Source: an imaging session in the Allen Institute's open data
# When the water stopped: motor cortex cells that responded more strongly on its return

A mouse was supposed to earn water by activating one neuron in its motor cortex. For the first 24 trials it succeeded every time, although the neuron seldom did anything. Noise in the neuron's optical signal was doing most of the work. Then the signal faded, and the mouse went more than three minutes without water.

This accident exposed something about the neighbouring cells. About one in eight was active during drinking. These cells responded strongly to the first drop of the session and only modestly once drops came every 10 to 14 seconds. When water returned after the drought, their response was about three and a half times its routine size, and it shrank back over two minutes. In this one mouse, activity that looked like a plain accompaniment of licking varied with how scarce water had been, perhaps through arousal or more vigorous movement.

## The circuit and the task

Layer 2/3 of motor cortex combines input from sensory cortex, thalamus and local neurons, and feeds the deeper cells that command movement. Its activity can be reshaped quickly by reward. On the same task, Daie and colleagues (2026, preprint) found that mice typically increase the activity of a single chosen neuron within tens of trials, while most surrounding cells change little.

Here, two-photon calcium imaging followed 224 active cells in primary motor cortex, at a nominal depth of 112 micrometres, near the top of layer 2/3. The mouse was a water-restricted female, seven and a half months old, of a Cas9-expressing line. The records name neither the calcium indicator nor any gene edit, so the cells may include both excitatory and inhibitory types. Responses below are percentage rises in fluorescence over resting level, an indirect measure of firing.

Each trial began with a water spout withdrawing and a brief tone. Whenever the chosen cell, the conditioned neuron, was brighter than a threshold, it drove the spout toward the mouth. Twelve or thirteen steps within ten seconds made a hit, and the next lick released water. Licks were recorded only when the tongue could reach the spout. The task lasted 12.4 minutes and yielded 35 hits in 63 trials. The experimenter's note reads "dense expression, no learning".

## The conditioned neuron won trials while nearly silent

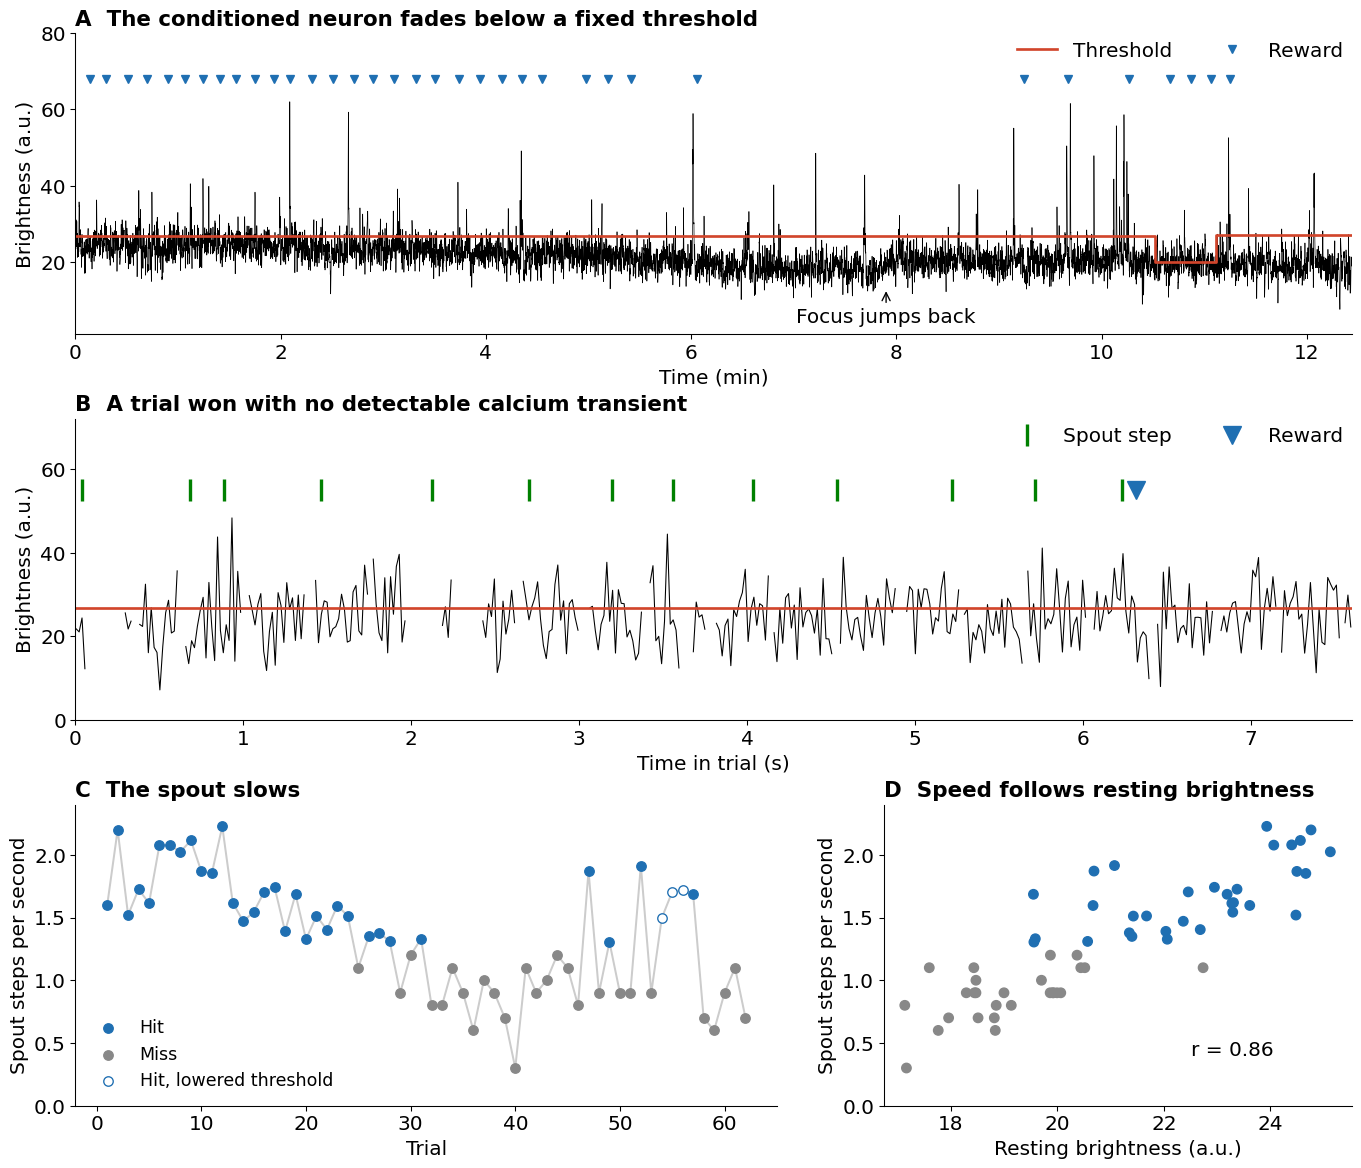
The conditioned neuron produced 57 detectable calcium transients during the task, each lasting a few tenths of a second (panel A). Yet 19 of the 35 hits contained none, including 15 of the first 24. Panel B shows one such trial, with gaps where the control computer skipped frames. The spout advances steadily while the signal merely flickers.

As is standard in this task, the threshold had been set at the cell's median brightness during an earlier rest period. For a cell that is usually silent, that is the middle of its measurement noise. In the first twelve trials, 35% of the frames between transients crossed the threshold. The flicker was almost uncorrelated from one frame to the next, as expected of photon noise, although isolated spikes could be hidden in it.

Real firing did help, but little. The moments around transients made up 7% of trial time and held 12% of the spout's steps. A transient added, on average, less than one step to a journey of twelve or thirteen.

The drought had a mainly optical cause too. By trials 32 to 40 the cell's resting brightness had fallen 26% from its level in the first twelve trials, and only 8% of quiet frames crossed the threshold. The spout slowed from 1.9 to 0.8 steps per second (panel C), and trials 32 to 46 all failed. Spout speed followed resting brightness with a correlation of 0.86 (panel D), or 0.70 with the steady trend over time removed. A change of settings near the third minute also weakened the drive to the spout by about a seventh.

Two processes dimmed the cell. The tissue drifted in depth, and the background of the whole field faded, possibly through bleaching, by 7% at the time of the drought and 23% by the end. Near the eighth minute the focus jumped back, probably because the experimenter reset it. At that point 42% of cells dimmed and 27% brightened by more than a tenth. The pattern matched how the cells flickered at heartbeat frequency (correlation 0.78), which marks it as movement in depth and not a change of brain state. The threshold was later lowered, apparently for trials 54 to 56, and all three were hits.

## Its firing showed no convincing learning

The conditioned neuron produced 3.3 transients per minute in the first half of the task and 5.8 in the second. That increase ranked among the top 16 of the 224 cells, and the median cell stayed at 2.1 per minute. Three of the last seven hits came on trials with two or more transients. This is the evidence in favour of learning.

Against it, the increase was borderline: a change that large, up or down, arose in about one in ten random reorderings of the trials. The cell had been more active still during the two-minute rest before the task, at 7.8 transients per minute. It did not respond to trial onset, and it was about equally active on hits and misses, at 4.8 and 4.3 per minute.

A likely reason is that the circuit had little to learn from. Reinforcement can strengthen a pattern of activity only if reward depends on that pattern. Early rewards arrived whether or not the cell fired, and during the drought its transients were too few to earn any.

## Drinking cells start with the lick

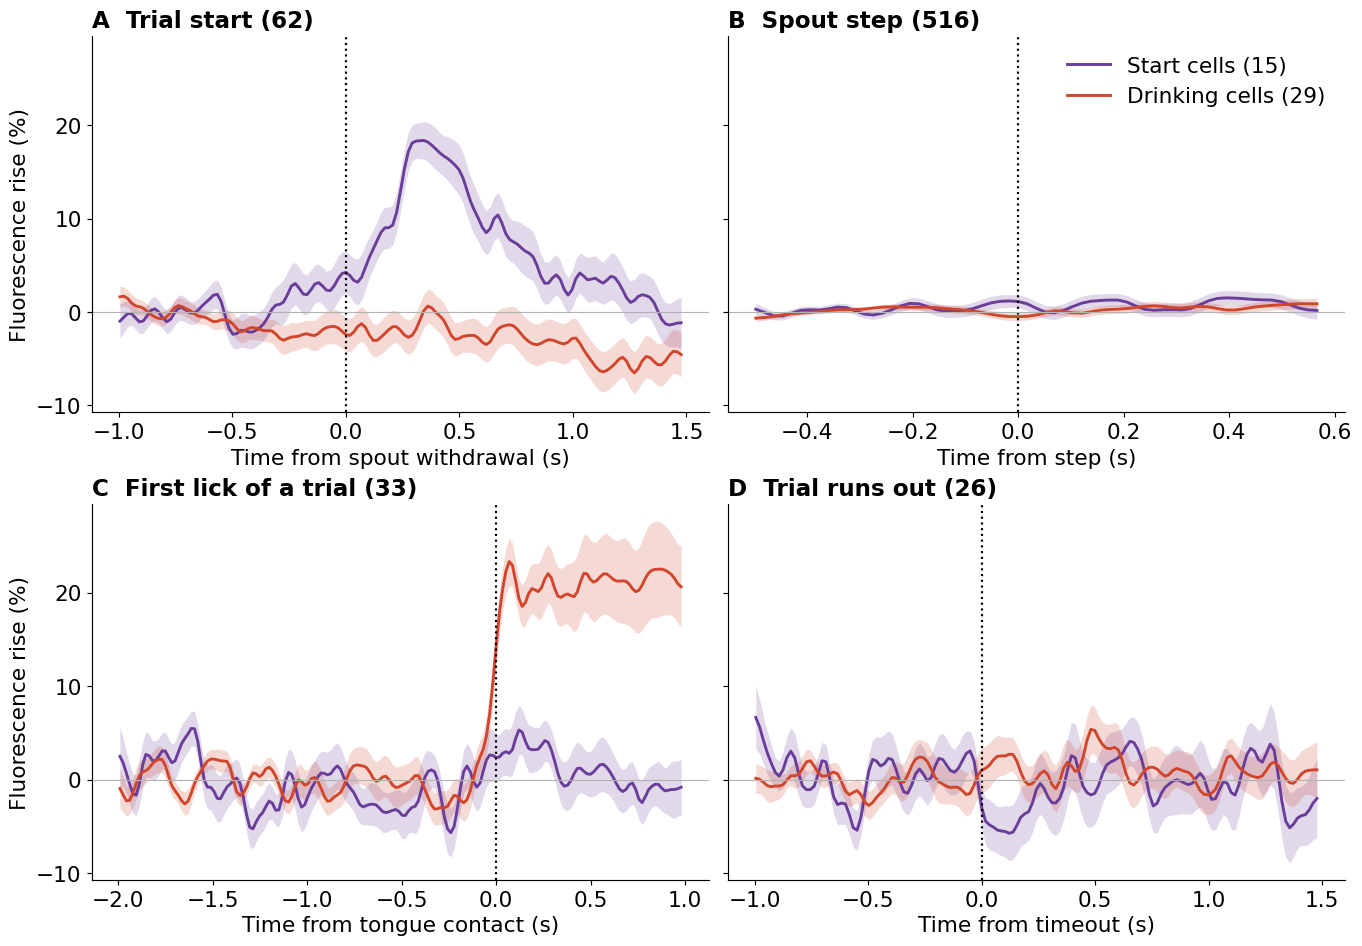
Twenty-nine cells, 13% of the population, were reliably active in the 1.5 seconds after water delivery. With activity shifted randomly in time, fewer than one cell qualified on average. These "drinking cells" were scattered across the field. The figure shows their average in red, with event counts in brackets and standard errors shaded.

They did not need water to respond. On 27 of 35 hits the tongue reached the spout before its final step, a median of one second before the reward. Where such a dry lick came well ahead of the water, the cells rose by 22% in the next half second, compared with 30% after the rewarded lick.

They also gave no advance warning (panel C). Between one second and a quarter of a second before the first tongue contact, none of the 224 cells significantly increased its activity. The drinking cells began to rise only in the last tenth of a second or so, just as the brain itself started to shift, presumably with the opening of the jaw. The two onsets are too close to put in order, but there was no slow preparatory build-up.

Licking moves the tissue in depth, in a direction that brightens most of these cells. The estimated effect, a tenth to a fifth of the routine response, is excluded from these numbers. Some may remain, since 5 to 8% of nearly silent patches passed the same test, so the count of drinking cells is approximate. Another 20 cells dimmed during drinking, but dimming is harder to tell from movement.

The timing would fit cells that receive a copy of the licking command, or sensation from the mouth, with the decision to lick being made elsewhere.

## The drinking response was largest when water was new or scarce

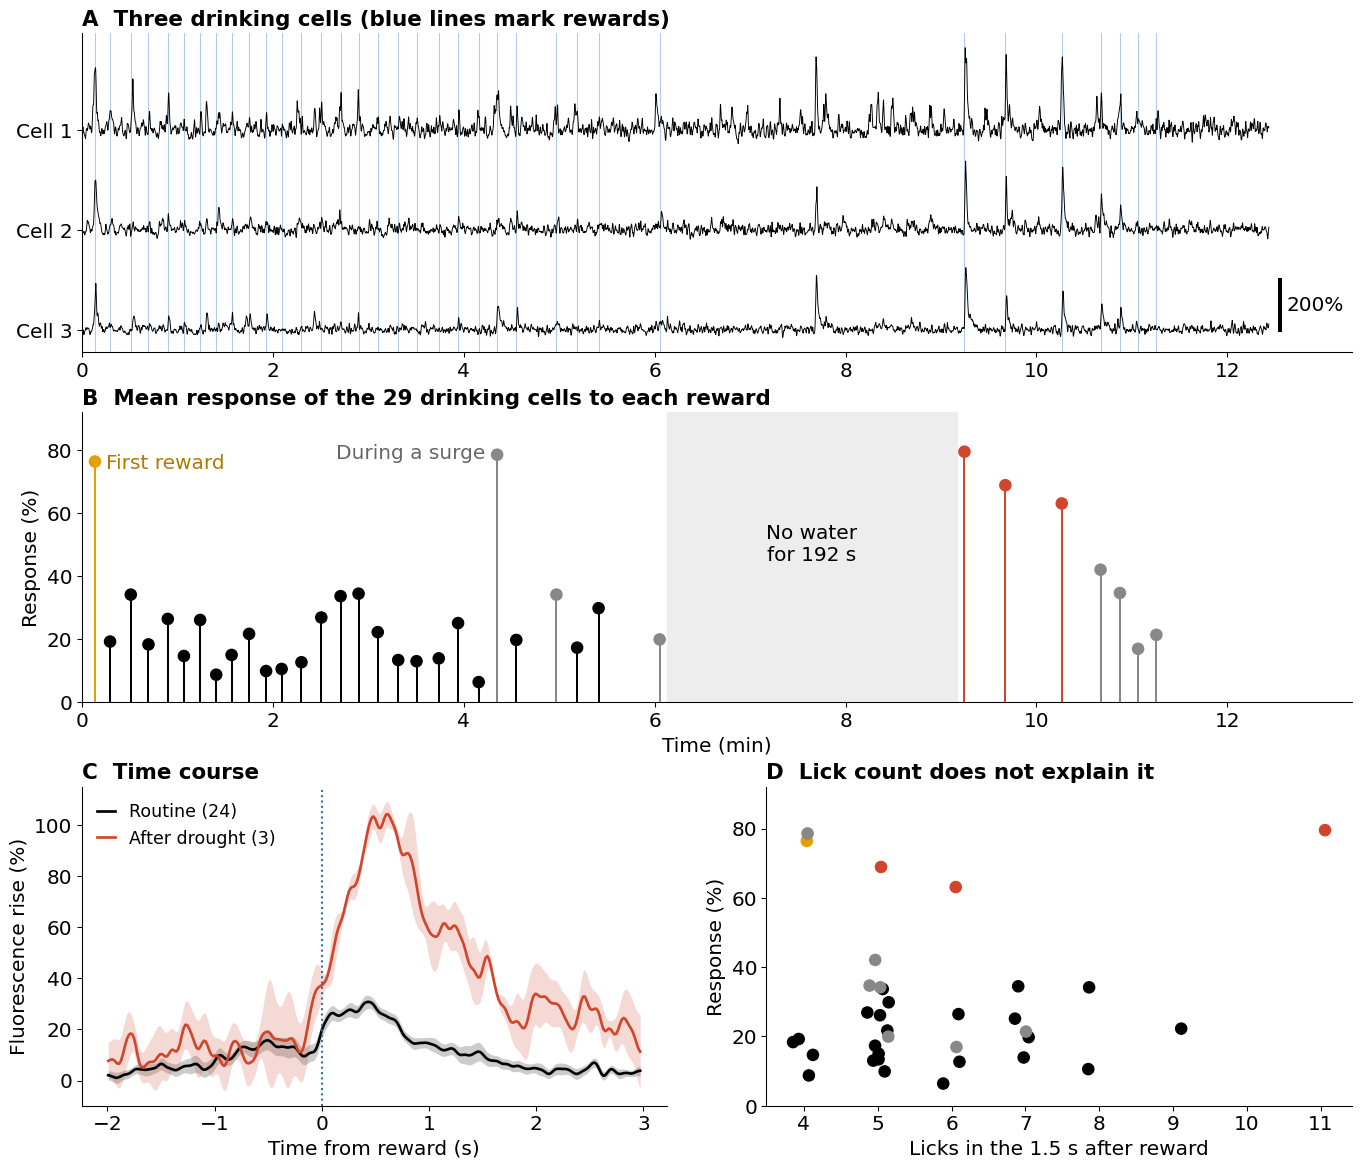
The first reward of the session raised the drinking cells' fluorescence by 76%, averaged over 1.5 seconds. The second, ten seconds later, raised it by 19%. Across 24 routine rewards before the drought, each following the last by no more than about 14 seconds, the response averaged 20% and never exceeded 34% (panel B, black). This leaves out one reward that fell within a population surge, described below.

After 192 seconds without water, the next seven rewards evoked 80, 69, 63, 42, 35, 17 and 21%. The first three, shown in red, averaged 71%. All 29 cells responded more to these three than to routine rewards, and 21 more than doubled their response. Some cells that barely registered a routine drop now produced among their largest signals of the session (panel A).

The extra activity came mainly during consumption. It built up after the rewarded lick, peaked at about 0.6 seconds and had largely subsided by two seconds (panel C). It was also selective, since the other 195 cells showed no average increase. Over all 35 rewards, the more drops the mouse had received in the preceding minute, the smaller the response (correlation −0.65). That relation rests on the first reward and the three after the drought, and falls to about −0.2 without them.

The effect seems to depend on more than the last interval. Before the drought, waits of 25 and 38 seconds were followed by responses of only 34 and 20%. After it, similar waits of 26 and 35 seconds were followed by 69 and 63%. The decline was not governed by one fixed rate either. The opening response was gone after a single reward, whereas the later one took five.

Several simpler explanations fall short. The cells were not picked for this behaviour: 25 cells chosen only from rewards before the drought rose from 21% to 72% after it. The surrounding mesh of axons and dendrites changed by only a few percent. The focus jumped during the drought, but the response returned to its routine size without another refocusing, and drinking cells that gain little or nothing from the shift in depth still went from 20 to 50%. The first drop after the drought did provoke extra licking, with 11 contacts against the usual six, but the next two drew only five and six (panel D). Allowing for lick count, brain movement and time in the session left the correlation with recent rewards almost unchanged, at −0.63.

Those three rewards also followed real transients in the conditioned neuron, so they might have been special because they were earned. However, routine rewards with and without such a transient evoked similar responses, 18 and 20%.

Two observations argue against calling this a pure signal of reward surprise. The brain shifted further sideways during the drinks after the drought, so the mouse may have moved more forcefully without licking more often. And the drinking cells, as a group, were just as active during a population surge in mid-drought, with no water at all. Water after scarcity may therefore act by arousing the animal or invigorating its movements.

Other work offers a precedent and a possible mechanism. Lee and colleagues (2022) found that pyramidal neurons in mouse motor cortex respond to a novel reward and habituate to it over a week of conditioning. This session suggests that a similar decline can happen in seconds and be reversed in minutes. Szadai and colleagues (2022) showed that reward and punishment recruit VIP interneurons throughout the cortex. These cells inhibit other inhibitory cells and so can release their neighbours from inhibition.

A reasonable guess is that the drinking cells receive a fairly constant input from licking, which is amplified by such disinhibition, or by neuromodulators, when water has been scarce. Some of them might be VIP cells themselves. The recording cannot decide this, and the observation rests on one drought and one first reward.

## A few cells mark the start of a trial, but none the spout's steps

Up to fifteen cells, 7% of the population, responded as a trial began, where about one would be expected by chance. They appear in purple in the figure of trial events. Their signal peaked at 18%, about a third of a second after the spout began to withdraw, and had halved by 0.7 seconds. Only one was also a drinking cell. Withdrawal and tone were just 0.18 seconds apart, so either could be the trigger.

So could a flinch. On 85% of trials the brain jerked sideways, peaking at the same moment as the cells. Most of them were sensitive to focus, although no shift in depth was detected. With the jerk allowed for, most of the average response remained, but no more than eight cells stood out individually.

Unlike the drinking cells, the start cells did not respond more when water had been missed. Their mean response was 13% after a miss and not reliably different after a hit. They kept responding through the drought. Scarcity was thus followed by a larger response of one kind without a comparable increase in the other.

The spout's individual steps left no detectable trace. Because noise triggered most of them, they were close to being externally imposed stimuli. Across 516 steps away from licking, no cell was significantly excited, and the population average changed by less than 0.1%. Even the start cells ignored them. About six cells did drift up or down as the spout neared, against two expected by chance, but they could have been following elapsed time or licks that fell short. When a trial ran out without water, only one cell responded, no more than chance predicts, although nothing announced a timeout except the spout ceasing to move.

The start cells may follow the flinch itself, or an alerting input that needs a larger event than one small step. Feedback about the spout may well be represented elsewhere. In this patch, though, there was no visible report of each step for the circuit to compare with its own firing.

## The strongest activity came in two surges

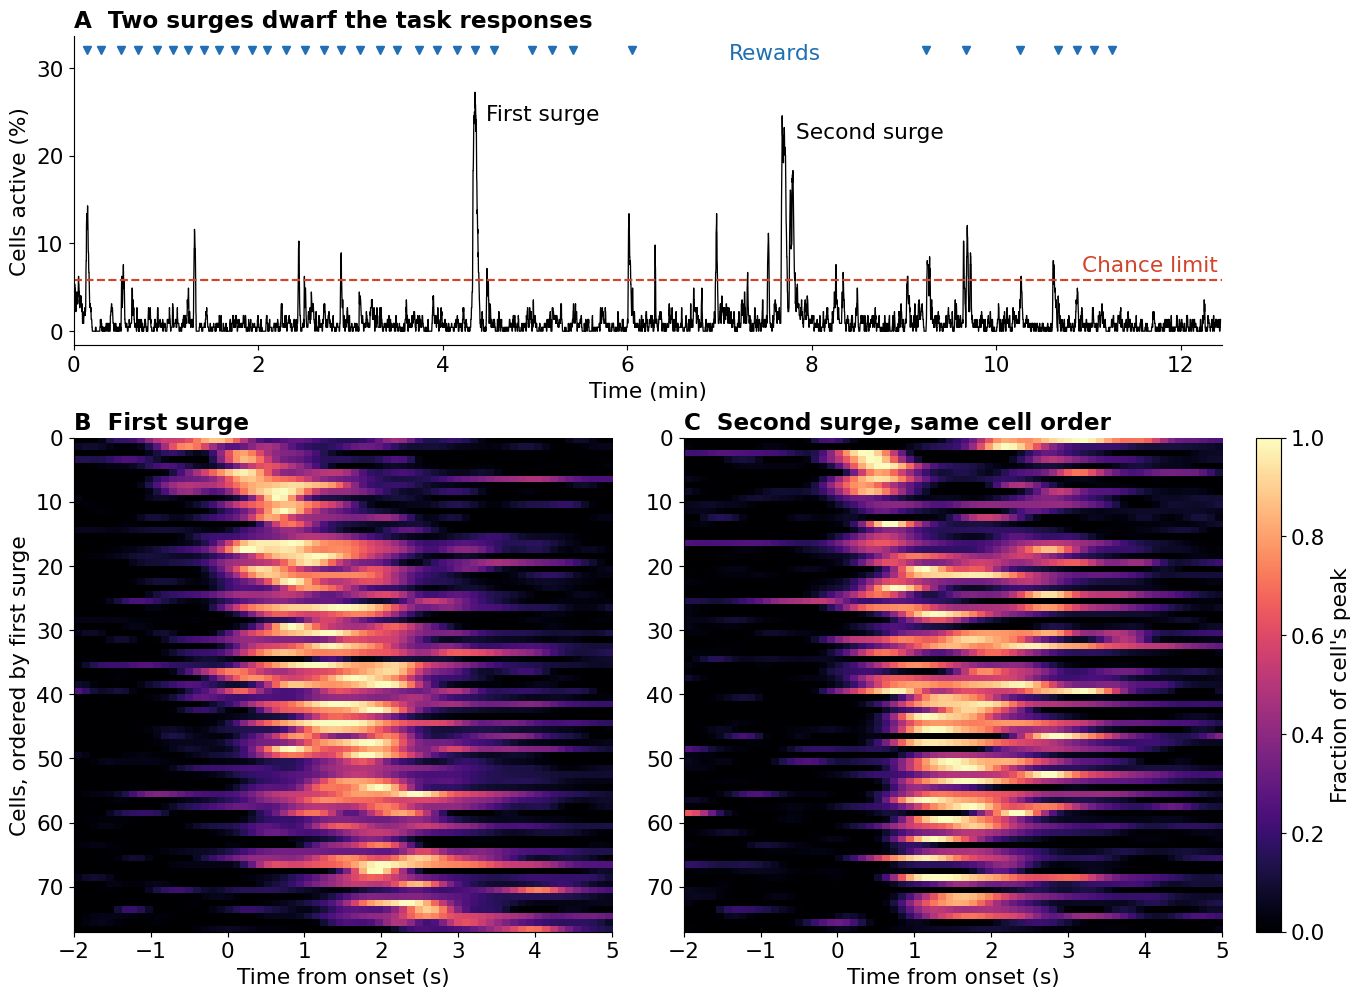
At a typical moment about 1% of the cells were clearly active, and a routine reward raised that to about 2%. Twice, the figure reached a quarter of the population, at 27 and 25% (panel A). Independent cells would rarely have exceeded 6% at any point in the session. The first surge lasted about four seconds and began before a reward, which accounts for the one large response in the middle of the routine rewards. The second came in two waves totalling seven seconds, about a minute from the nearest recorded lick and shortly before the focus jumped.

A third of all cells reached their highest signal of the task in these two episodes, which occupied 2% of its duration. The surges recruited 98 and 109 cells, with 77 in common where chance predicts 48. Shared cells typically tripled their fluorescence, and cells strongly driven in one surge were strongly driven in the other (correlation 0.79). They included 14 drinking cells and the conditioned neuron.

The cells also became active in a partly repeated order, spread over about 1.3 seconds (panels B and C). The rank correlation between the two orders was 0.51, or 0.40 after allowing for each cell's sensitivity to focus. A cell's timing was unrelated to its position, so this was not a wave crossing the field.

Both surges began with the brain shifting in the direction opposite to its shift during licking. So did most of about ten smaller bursts, each involving a tenth of the cells or a little more, which suggests that the surges were the extremes of a recurring event. Movement of the tissue alone should dim many cells while brightening others, and fewer than 1% clearly dimmed in the surges.

The likeliest explanation is real firing during a vigorous action, such as struggling or changing posture, with successive cells following its successive phases. Movement-related activity is known to be widespread in the mouse brain (Wang and colleagues, 2025). With no video available, neither the action nor its trigger can be named, and abnormal synchrony in densely labelled tissue is not excluded.

## What this patch of cortex appears to do

These superficial cells were quiet through most of the task. A few marked the start of a trial, a larger group joined in with licking, and a third of them were recruited together by two large events that were probably body movements. None visibly prepared the lick or registered the spout's single steps.

The drinking cells responded least to water when it was dependable and most when it was new or scarce. If such activity helps to open the circuit to plasticity, which is a guess, then the long run of free rewards was doubly unhelpful. It carried almost no information about the conditioned neuron, and it kept the local response to reward at its weakest.

